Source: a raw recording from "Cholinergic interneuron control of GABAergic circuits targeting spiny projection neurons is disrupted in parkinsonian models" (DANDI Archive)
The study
The authors ask how striatal cholinergic interneurons, which release acetylcholine, influence GABAergic circuits that target spiny projection neurons, and compare healthy mice with mouse models of Parkinson's disease.

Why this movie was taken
It is one of many repeated trials, over several mice, slices and fields, made to measure electrically evoked acetylcholine release in control and model mice. This is a control (C57BL/6, male; mouse 3, slice 1, field 4, trial 2). A live 280 µm sagittal striatal slice expresses GRAB-ACh3.0, a membrane sensor that brightens when it binds extracellular acetylcholine, imaged by two-photon at 920 nm. Left: fluorescence, fixed contrast. Right: dF/F against the 3 s before the pulse, -20% (black) to +150% (white). A single electrical pulse is logged at 4.95 s, from a bipolar electrode outside the field. The scanned disc is 50 µm across (0.13 µm raw pixels, enlarged 3x); black corners and central dot are unscanned. The clip covers 0 to 12.28 s, 240 frames about 0.05 s apart, from a 649-frame recording. Frames are smoothed over 3 frames and in space; fine flicker is photon noise. Motion and bleaching are uncorrected; orientation may be rotated or mirrored. Any drug in this trial is not stated.

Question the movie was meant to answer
Does sensor fluorescence change around a single electrical pulse in a control slice, and if so when, where and for how long?

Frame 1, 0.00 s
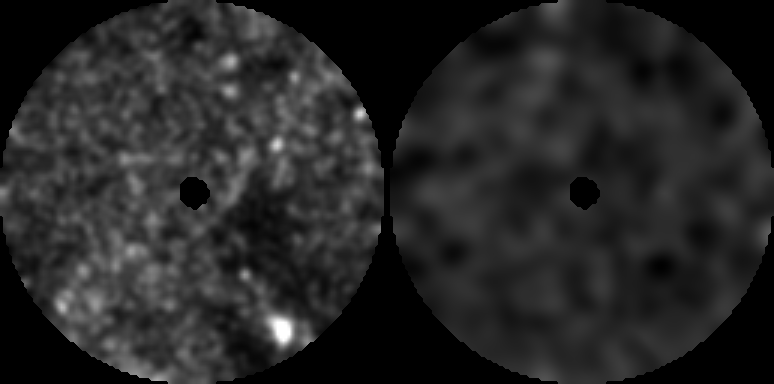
The striatal slice is at rest, with the GRAB-ACh3.0 sensor reporting whatever acetylcholine surrounds its membranes before any stimulus. Cholinergic interneurons are only a few percent of striatal neurons, but each spreads a dense, highly branched axon through the neuropil, and in slices many fire spontaneously. From other work, acetylcholine released from their varicosities acts on nicotinic and muscarinic receptors, including those on GABAergic circuits controlling spiny projection neurons, and acetylcholinesterase destroys it quickly. The sensor, built on a muscarinic receptor scaffold, brightens on binding, so it tracks the balance between release and breakdown, with its own kinetics added.

Sensor-bearing membrane fills most of the field as fine, grainy neuropil, with a few thin process-like strands. The darker area beside the centre probably holds a cell body, vessel or fibre bundle with little sensor; the compact bright spot near it could be concentrated sensor or autofluorescent material.

The dF/F is low and patchy, close to its pre-pulse reference, so no release event stands out from photon noise. This does not mean acetylcholine is absent, because a steady tone would be included in the reference. The coming pulse will test whether local cholinergic axons can be driven to release together, and how quickly the transmitter signal clears.

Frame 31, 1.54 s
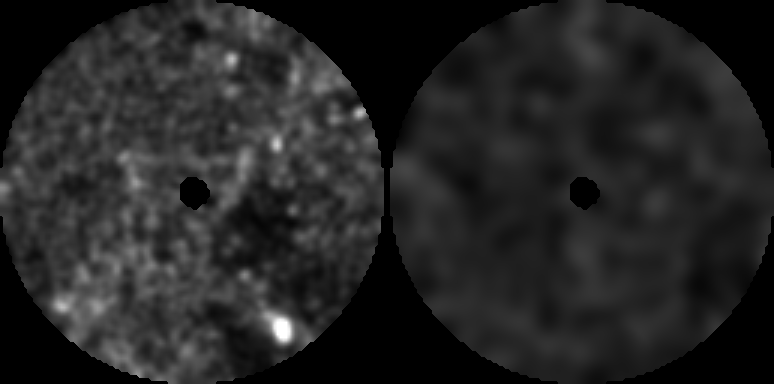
The slice remains at rest: over these 1.5 s the cholinergic axons produce no release large or synchronous enough for GRAB-ACh3.0 to show above photon noise. Faint dF/F patches appear in different places from one moment to the next and do not persist, grow or spread, so they are not evidence of local release. The thin sensor-bearing strands, the compact bright spot and the sensor-poor area keep their places, so the same membranes are still being sampled.

Any spontaneous firing of cholinergic interneurons here is therefore either too sparse, too unsynchronised or too quickly cleared by acetylcholinesterase to resolve; a steady tone, or silent axons, would look the same. The field is not perfectly level, however: its mean dF/F slides from about 5% to 2-3%, in middle and rim alike. So smooth and uniform a fall looks like bleaching of the sensor rather than a change in release, although a slowly falling acetylcholine tone would give the same trace. It is far too slow to resemble a shared volley.

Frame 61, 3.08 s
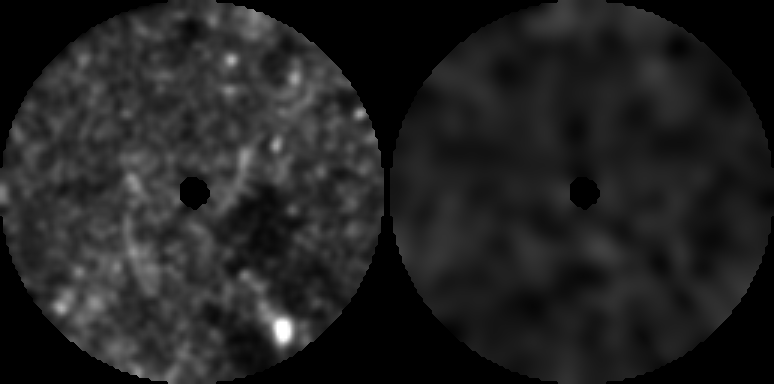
The slice is still at rest, with no release from the cholinergic axons that rises above the slow slide of the baseline. GRAB-ACh3.0 dF/F averaged over the field eases from about 2-3% to zero across this 1.5 s, and its faint patches change place within a fraction of a second, as photon noise does. Bound sensor from a real, sizeable release would probably stay bright for several successive frames and fade gradually, and no patch does that.

The neuropil, the sensor-poor area and the compact bright spot hold their positions, so movement does not explain the slide; gradual bleaching is the simplest reading, and a falling acetylcholine tone cannot be told from it. A thin strand beside the centre looks clearer now, but without a matching lasting rise in dF/F it is better read as noise or a slight focus change than as local release. Three seconds without an upward event make a large spontaneous, synchronous burst of cholinergic firing look uncommon here, although a steady low tone remains possible.

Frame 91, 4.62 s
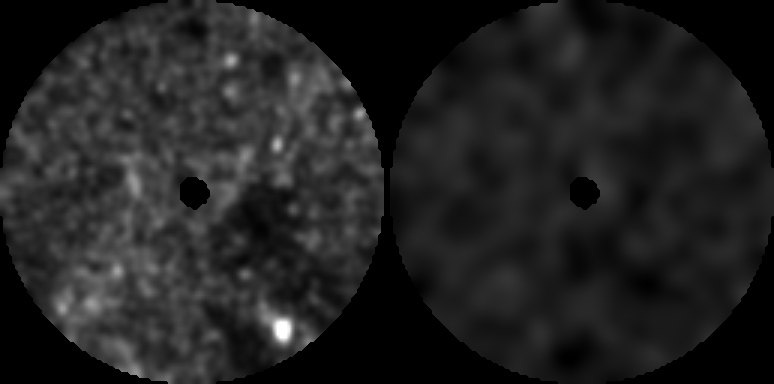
The slice is still at rest about a third of a second before the logged pulse, and its cholinergic axons have produced no resolvable release. GRAB-ACh3.0 dF/F stays near zero throughout the neuropil, with faint patches that do not last from one moment to the next. The strand beside the centre fades and returns without a lasting dF/F rise, which supports the earlier reading of noise or slight focus change.

These moments lie within the 3 s reference window, so an average near zero is partly built in. The first two seconds, outside that window, sat about 4 points higher, and the field has lost some 6 points since the start, quickly at first and then more slowly. That curve suits sensor bleaching, with no sign of a release event on top of it. The axons and sensor therefore enter the stimulus quiet but on a gently falling baseline, and dF/F cannot say how much acetylcholine is already bound or how much of the sensor's range remains free.

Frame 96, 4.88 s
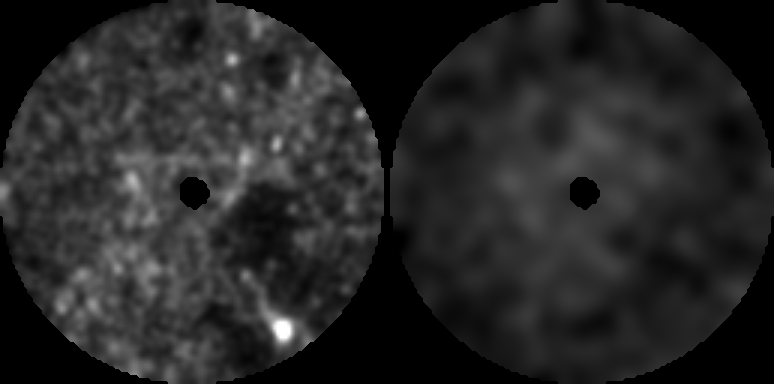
Acetylcholine appears to be starting to rise around the sensor-bearing membranes. Until 4.83 s, GRAB-ACh3.0 shows only the shifting noise of rest; at 4.88 s dF/F lifts together across the neuropil of the middle of the field, to roughly 15-25% at its brightest, while the rim stays near baseline. That breadth sets it apart from the earlier isolated patches, though one frame cannot yet show that it lasts.

The rise precedes the logged pulse by about 0.07 s, but three-frame smoothing mixes in the next frame, which probably spans the pulse, so this is not evidence of spontaneous release. Likewise, the central pattern may reflect which part of a spiral scan was sampled after the pulse, rather than a central source of transmitter. The likely cause is action potentials in many cholinergic axons, driven directly or through other inputs, releasing acetylcholine from their varicosities. The strands and bright spot hold their places, which argues against movement.

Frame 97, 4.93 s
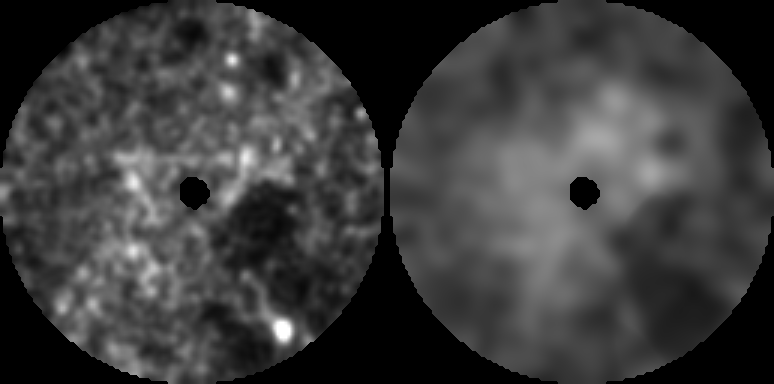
The cholinergic axons have released acetylcholine across much of this neuropil: GRAB-ACh3.0 dF/F now reaches roughly 50-70% over the middle of the field, near 80% or more in a few patches, and about 20% at the rim. Much of this stepwise growth comes from three-frame averaging. Allowing for it, the middle has jumped to near 85% within the single 50 ms scan that contains the pulse, while the rim is still at baseline in that scan. Many varicosities therefore probably fired almost together, faster than this movie can follow, with their transmitter overlapping in the extracellular space. The centre-to-rim gradient fits a scan that visits the rim before the pulse and the middle after it, and other control fields show the same gradient.

The sensor-poor area rises less, to about 20%, as expected if a cell body, vessel or fibre bundle holds little membrane. The compact bright spot shows no clear dF/F rise, favouring autofluorescence or sensor that acetylcholine cannot reach. Brighter patches could mark denser release sites, but noise remains possible.

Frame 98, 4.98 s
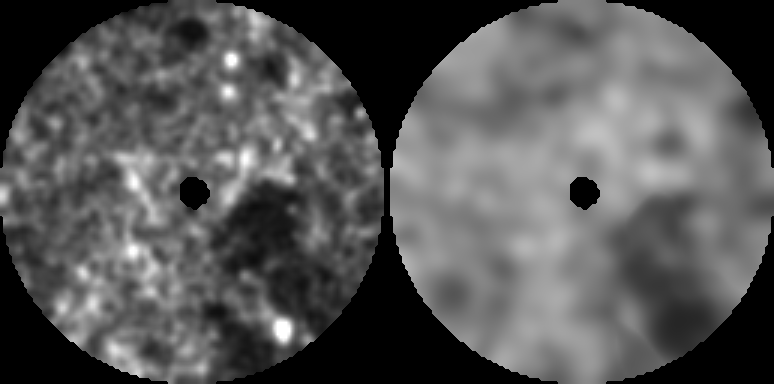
Acetylcholine is now elevated throughout the sampled neuropil: GRAB-ACh3.0 dF/F averages about 80% in the middle of the field and 65% at the rim, near 100% in small patches. Spread from a central source would take roughly half a second over some 25 µm at the diffusion rate used in models of striatal acetylcholine (PMC8878708), so this near-levelling within one frame supports scan timing as the cause of the centre-to-rim gradient. Release sites are more likely spread through the whole field, as expected from the dense, overlapping cholinergic axons. The further climb in the middle is what frame averaging makes of an abrupt jump, so it does not show that release is still under way.

The sensor-poor area rises to about 35-40% as displayed. Damping of dim pixels exaggerates its weakness: in raw fluorescence it gains about half its resting level, against nearly three quarters in the neuropil, so some responsive membrane lies there. The compact bright spot stays below 10%, its steady light diluting any response. A small round patch near the rim also rises only to about 40%; it coincides with bright puncta, which suits fluorescent material that barely senses acetylcholine.

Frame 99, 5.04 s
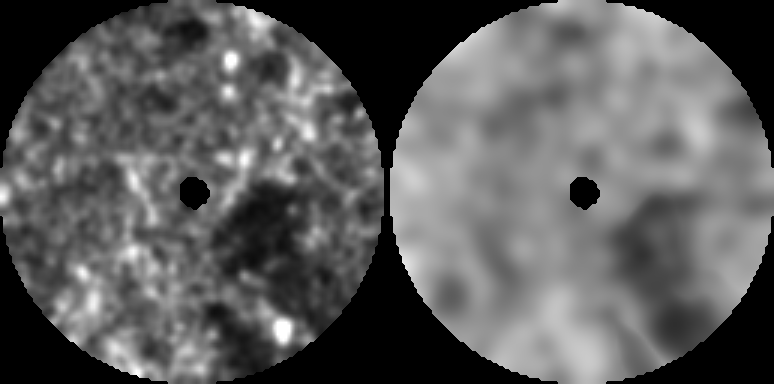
The acetylcholine signal has stopped climbing in the middle of the field and is at or just past its displayed peak, about 0.1 s after the logged pulse. GRAB-ACh3.0 dF/F there has eased to roughly 70-75%, while the rim has risen to about 80-85%, with its brightest patches above 95%. The true summit probably came earlier, within a scan of the pulse, and frame averaging has delayed and flattened it. New release has therefore probably ended, and acetylcholinesterase, diffusion and sensor unbinding are already winning.

The rim now exceeds the middle, as expected if each scan samples the middle later along the same time course, and not if transmitter spread from a central source.

The sensor-poor area stays near 35-40% and the compact bright spot near 13%. The small round patch near the rim keeps its place, at little more than half the level of the neuropil. It still lies on bright puncta, so steady, unresponsive fluorescence is likelier there than a lack of sensor or noise.

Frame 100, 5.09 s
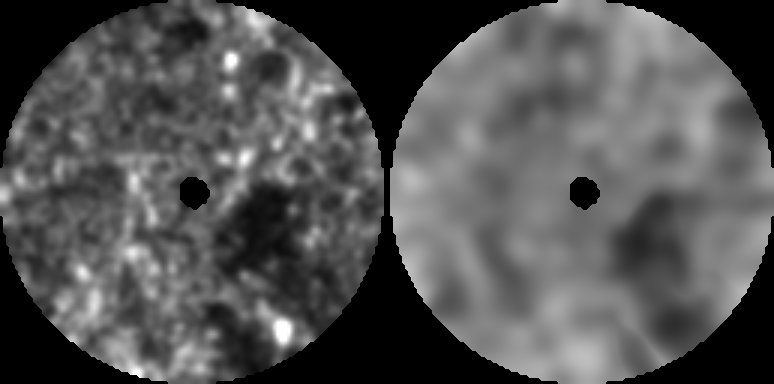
Acetylcholine is now being cleared faster than it is released. GRAB-ACh3.0 dF/F has fallen throughout the neuropil, to roughly 55-65% in the middle and 65-75% at much of the rim, about 0.14 s after the logged pulse. The axons therefore probably gave one brief volley, and acetylcholinesterase, with some diffusion, is removing the transmitter. Free acetylcholine has probably dropped further than this, because the sensor dims only as it unbinds.

Middle and rim fall together, which suits local breakdown throughout the field better than a pool draining outward. The rim stays higher, again consistent with the scan offset. Membranes hold their places, so movement is an unlikely cause, and bleaching would not follow a sudden rise with so quick a drop.

The sensor-poor area falls too, from about 35% to 20-30%, so its weak signal follows the same clearance. The compact bright spot stays near 14%. The small round patch near the rim keeps about two thirds of the neuropil level, so its contrast persists and supports a real, poorly responsive structure.

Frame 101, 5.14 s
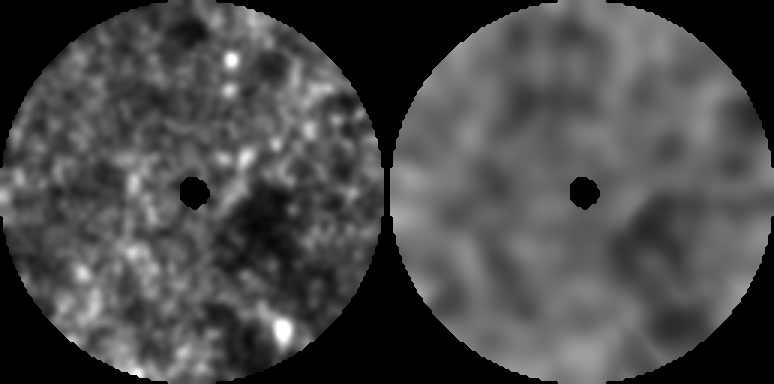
The neuropil is still clearing acetylcholine, about 0.19 s after the logged pulse. GRAB-ACh3.0 dF/F has slipped further, to roughly 40-50% in the middle and 50-60% along much of the rim, with no patch rising against the trend. Continued decline without a second rise fits one synchronous volley from the cholinergic axons and little sustained firing afterwards. The pace is set by removal of transmitter and by sensor unbinding, which this movie cannot separate. In striatal slices, inhibiting acetylcholinesterase prolongs single-pulse signals from this sensor (PMC13449880), so breakdown matters on this time scale. Modelling puts clearance beyond a few micrometres from release sites at hundreds of milliseconds (PMC8878708).

Elongated weaker and stronger bands lie side by side in the neuropil on the far side of the centre from the sensor-poor area. The uneven pattern matches the one near the peak at 4.98 s, although the two averages share no raw frames, and no such match exists at rest. It therefore reflects the tissue more than photon noise: membranes with different shares of responsive sensor, or uneven release or clearance. The sensor-poor area remains low, near 20%.

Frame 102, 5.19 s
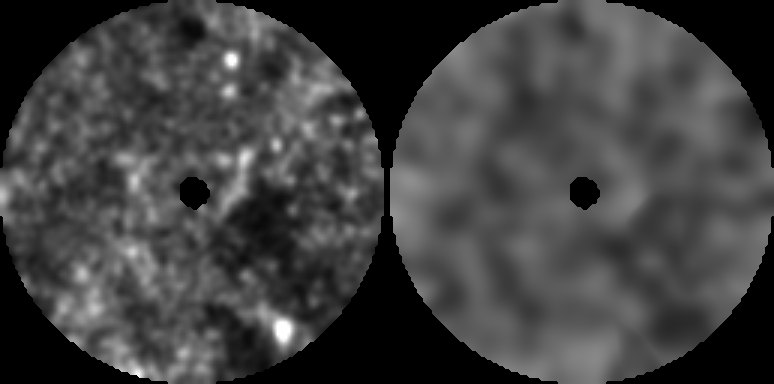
The neuropil keeps clearing acetylcholine about 0.24 s after the logged pulse, but each step down is now smaller. GRAB-ACh3.0 dF/F is roughly 30-40% in the middle and 40-50% along much of the rim, so the middle has lost over half its peak in about 0.15 s. Losses that shrink with the remaining signal suit a roughly exponential decay, as expected when no new release is added and bound sensor unbinds while acetylcholinesterase lowers free transmitter.

The sensor-poor area hardly changes in this step, so the neuropil is now falling toward its level and the contrast between them is fading. One patch, along the strand beside the centre, holds near 55% while its surroundings dim to about 37%, although the two matched near the peak at 5.04 s. That gap is larger than any this patch showed at rest, so slower local clearance, or a little later release, is a fair possibility and photon noise alone a weak one. The weaker bands persist in averages that share no raw frames with those at the peak, so they belong to the tissue.

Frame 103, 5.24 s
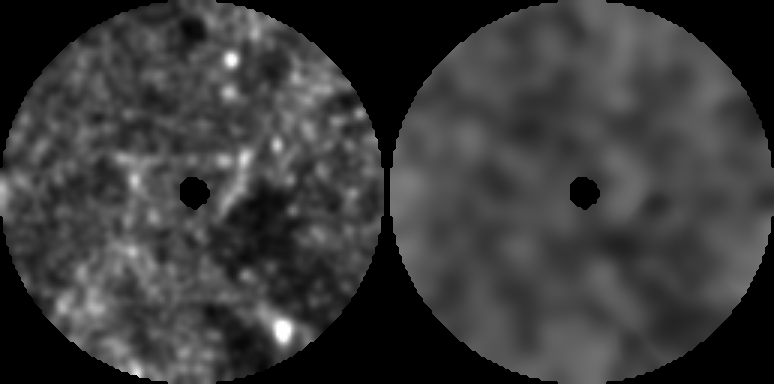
The neuropil is still clearing acetylcholine about 0.29 s after the logged pulse, but the fall is slowing further. GRAB-ACh3.0 dF/F is now roughly 25-30% in the middle and 30-40% along much of the rim, only about 5-10 points lower than one frame ago. Shrinking steps without a rebound again suit one volley followed by passive decline, with breakdown of transmitter and sensor unbinding together setting the pace. The remaining signal is still above rest, so the membranes have not yet recovered.

The patch beside the strand has eased only to about 48%, while its surroundings have dropped to about 29%, so the gap between them has not closed. Its decay is lagging, as slower local clearance or a small late release would produce. A rim patch on the far side of the centre also remains high but has dimmed, so slower clearance or noise is likelier there than new release. The sensor-poor area, near 20%, now differs little from the weaker neuropil.

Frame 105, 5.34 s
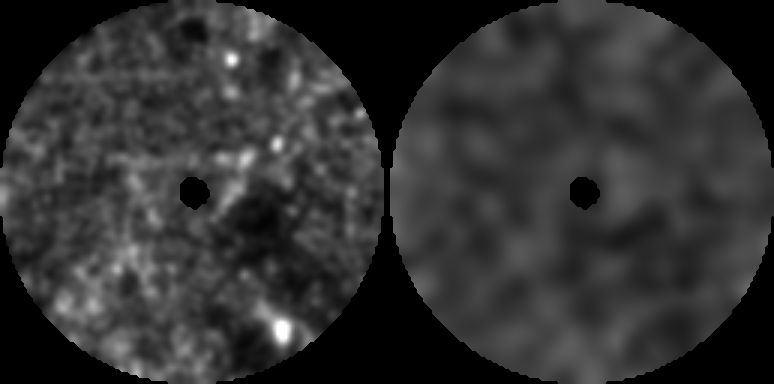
The neuropil has lost most of its evoked acetylcholine signal by about 0.39 s after the logged pulse, and it is still relaxing toward rest. GRAB-ACh3.0 dF/F has eased to roughly 15-25% over most of the field, with scattered patches near 30-35%, so the middle has dropped from its peak to about a quarter of it in some 0.3 s. The rim now barely exceeds the middle, as expected if the scan offset matters less once the signal changes slowly. No second rise appears, so sustained or rebound release large enough to resolve remains unlikely; lingering transmitter and sensor unbinding could both feed this tail.

The patch beside the strand stays above its surroundings, near 33% against 18%. The gap was already there at 5.19 s, and the two averages share no raw frames, so photon noise alone is a weak explanation. A more responsive process would have stood out at the peak too, and this patch did not. Slower local clearance fits better; a small late release or a slight focus change remains possible.

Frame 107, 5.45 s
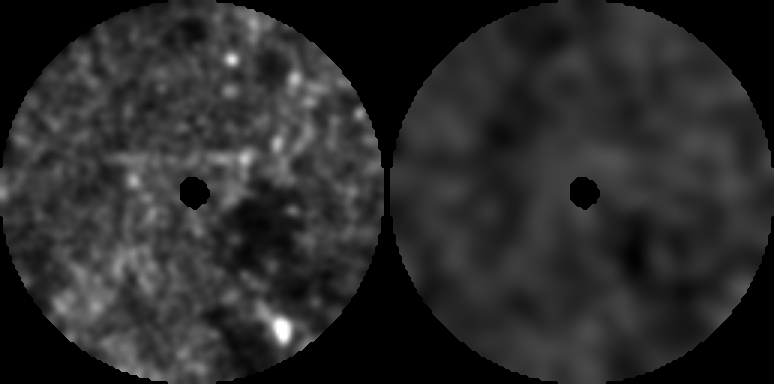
The neuropil is nearing rest about 0.5 s after the logged pulse, with GRAB-ACh3.0 dF/F down to roughly 10% on average and close to zero in its weakest patches. The drop over this 0.1 s is only some 5-10 points, so the tail is still shrinking in ever smaller steps. The whole decline follows one exponential with a time constant near 0.23 s, much the same from middle to rim. Breakdown and unbinding thus appear to proceed alike across the field, with no resolvable second release from the cholinergic axons.

The patch beside the strand has fallen to about 17%, only some 6 points above its surroundings, so its lag is ending. A patch that equalled its neighbours at the peak, trailed them and then rejoined them suits slower local clearance better than continuing release. The sensor-poor area includes a spot slightly below zero; with so little sensor there, dF/F is noisy, so this is not evidence that acetylcholine fell below its resting level.

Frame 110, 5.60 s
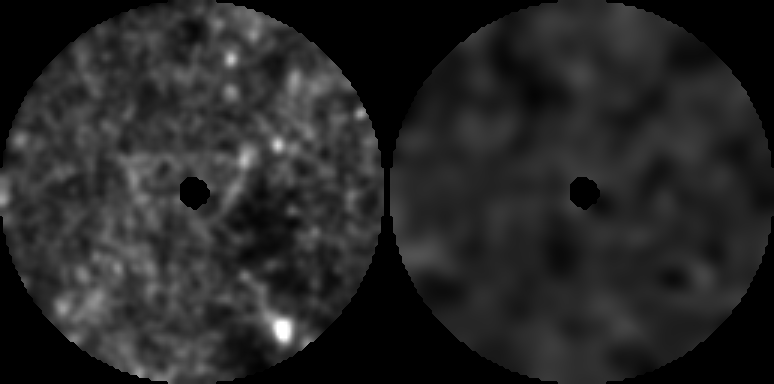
The neuropil is close to rest about 0.65 s after the logged pulse, but the last of the acetylcholine signal is still draining. GRAB-ACh3.0 dF/F has drifted from roughly 10% to about 5% on average. In any single patch this is lost in photon noise, with scattered patches slightly below zero, yet averaged over the field it still stands some 6-7 points above the slowly falling baseline, many times the field's own flicker. Bound sensor, or a little transmitter, therefore remains throughout the neuropil rather than at a few sites.

A patch at the very rim reaches about 30-35%, but its neighbours do not follow and the edge is noisier than the middle, so it is not evidence of new release. The below-zero spot in the sensor-poor area has faded while others appeared elsewhere, which supports the noise reading.

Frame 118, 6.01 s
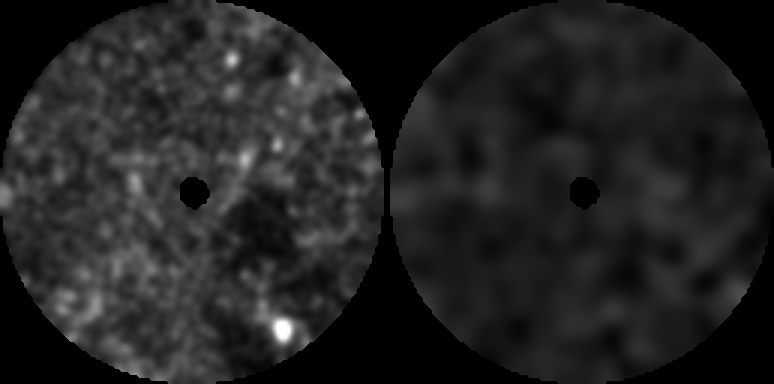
The neuropil completes its return to rest during this interval, about 1.06 s after the logged pulse. Averaged over the field, GRAB-ACh3.0 dF/F eases from about 5% at 5.60 s to 1% near 5.85 s and zero now, leaving only about 1-2 points above the slowly sinking baseline. The evoked signal therefore lasts about 1 s in the field as a whole, though in any single patch it vanished sooner. The cholinergic axons show no field-wide second release. Nor does the signal fall below its expected baseline, so the movie gives no sign of a pause in a resting acetylcholine tone; a small pause, one covered by this tail, or a tone too low for this sensor would go unseen.

The rim patch noted at 5.60 s has faded, as noise would. Another, at the rim beyond the sensor-poor area, holds near 25% from about 5.85 s to now, longer than frame averaging alone explains. It does not spread, and this edge flickers more than the middle, so dim-edge noise or a slight focus change is likelier than local release, though a small event cannot be excluded.

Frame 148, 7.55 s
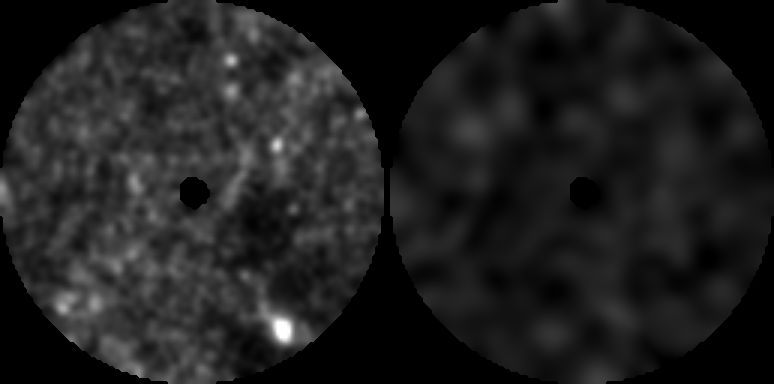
The neuropil stays at rest from about 1.1 to 2.6 s after the logged pulse, and the cholinergic axons show no delayed or repeated field-wide release. GRAB-ACh3.0 dF/F averages about 2 points below zero, with faint patches that change position. This continues the slow decline seen before the pulse, so bleaching explains it without a fall in acetylcholine. In striatal slices, cholinergic interneurons driven through thalamic inputs pause for about 0.6-1 s after firing (PMC12187130). A pause of that length here would have fallen mostly under the sensor's own decay, so the absence of a dip does not rule it out.

The rim patch beyond the sensor-poor area is gone by 6.27 s, reappears near 20% for about a quarter of a second around 7.1 s and fades again. Coming and going at a noisy edge favours noise over lasting local release. The strands and the compact bright spot keep their places, so the same membranes are still sampled, and the return to baseline is unlikely to be tissue drifting out of focus.

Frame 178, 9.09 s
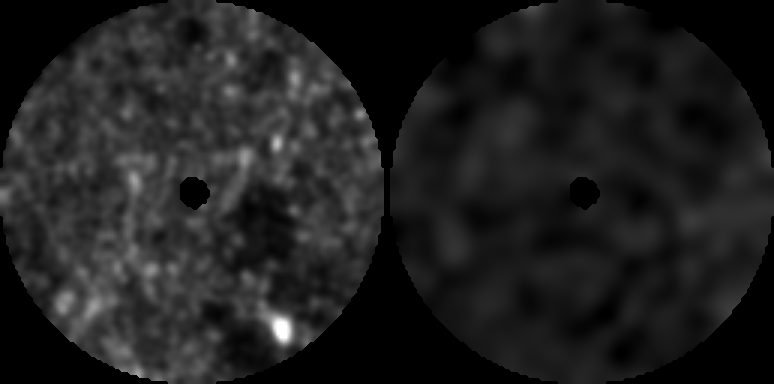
The neuropil remains at rest from about 2.6 to 4.1 s after the logged pulse, with no sign that the cholinergic axons released acetylcholine again together. GRAB-ACh3.0 dF/F stays near zero, perhaps a few points below in places, and most faint patches are gone by the next sampled moment. The flat signal shows that this volley triggered no lasting change in acetylcholine level that the sensor can resolve, although a few points of bleaching could mask, or mimic, a small shift in tone.

The rim beyond the sensor-poor area brightens weakly, most clearly at 8.32 s, but the patch moves and dims instead of decaying in place, so edge noise is likelier than local release. The thin strand on the far side of the centre becomes clearer toward 9.09 s without a matching dF/F rise. Noise or a slight focus change explains that better than transmitter, while the other landmarks hold their places.

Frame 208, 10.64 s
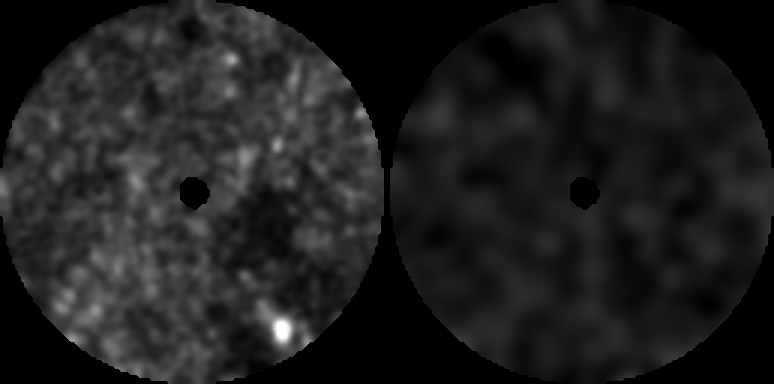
The neuropil stays at rest from about 4.1 to 5.7 s after the logged pulse, and its cholinergic axons show no further joint release. GRAB-ACh3.0 dF/F averages 3-4 points below zero, continuing the slow decline that bleaching would give. The brightest small patch, at 10.12 s in the dim tissue beyond the sensor-poor area, is gone within about 0.1 s. The evoked signal took over twice as long to fall to a third, so this lone patch, where little sensor makes dF/F noisy, is better read as photon noise than as a brief release.

The thin strand on the far side of the centre, clear at 9.09 and 9.35 s, blurs again by 10.64 s, and the oblique strand softens too. Neither has a lasting dF/F change, which supports noise or slight focus change over transmitter. The rest after the pulse is now almost as long as the baseline before it, making spontaneous, field-wide release look uncommon in this trial, though sparse firing could continue unseen.

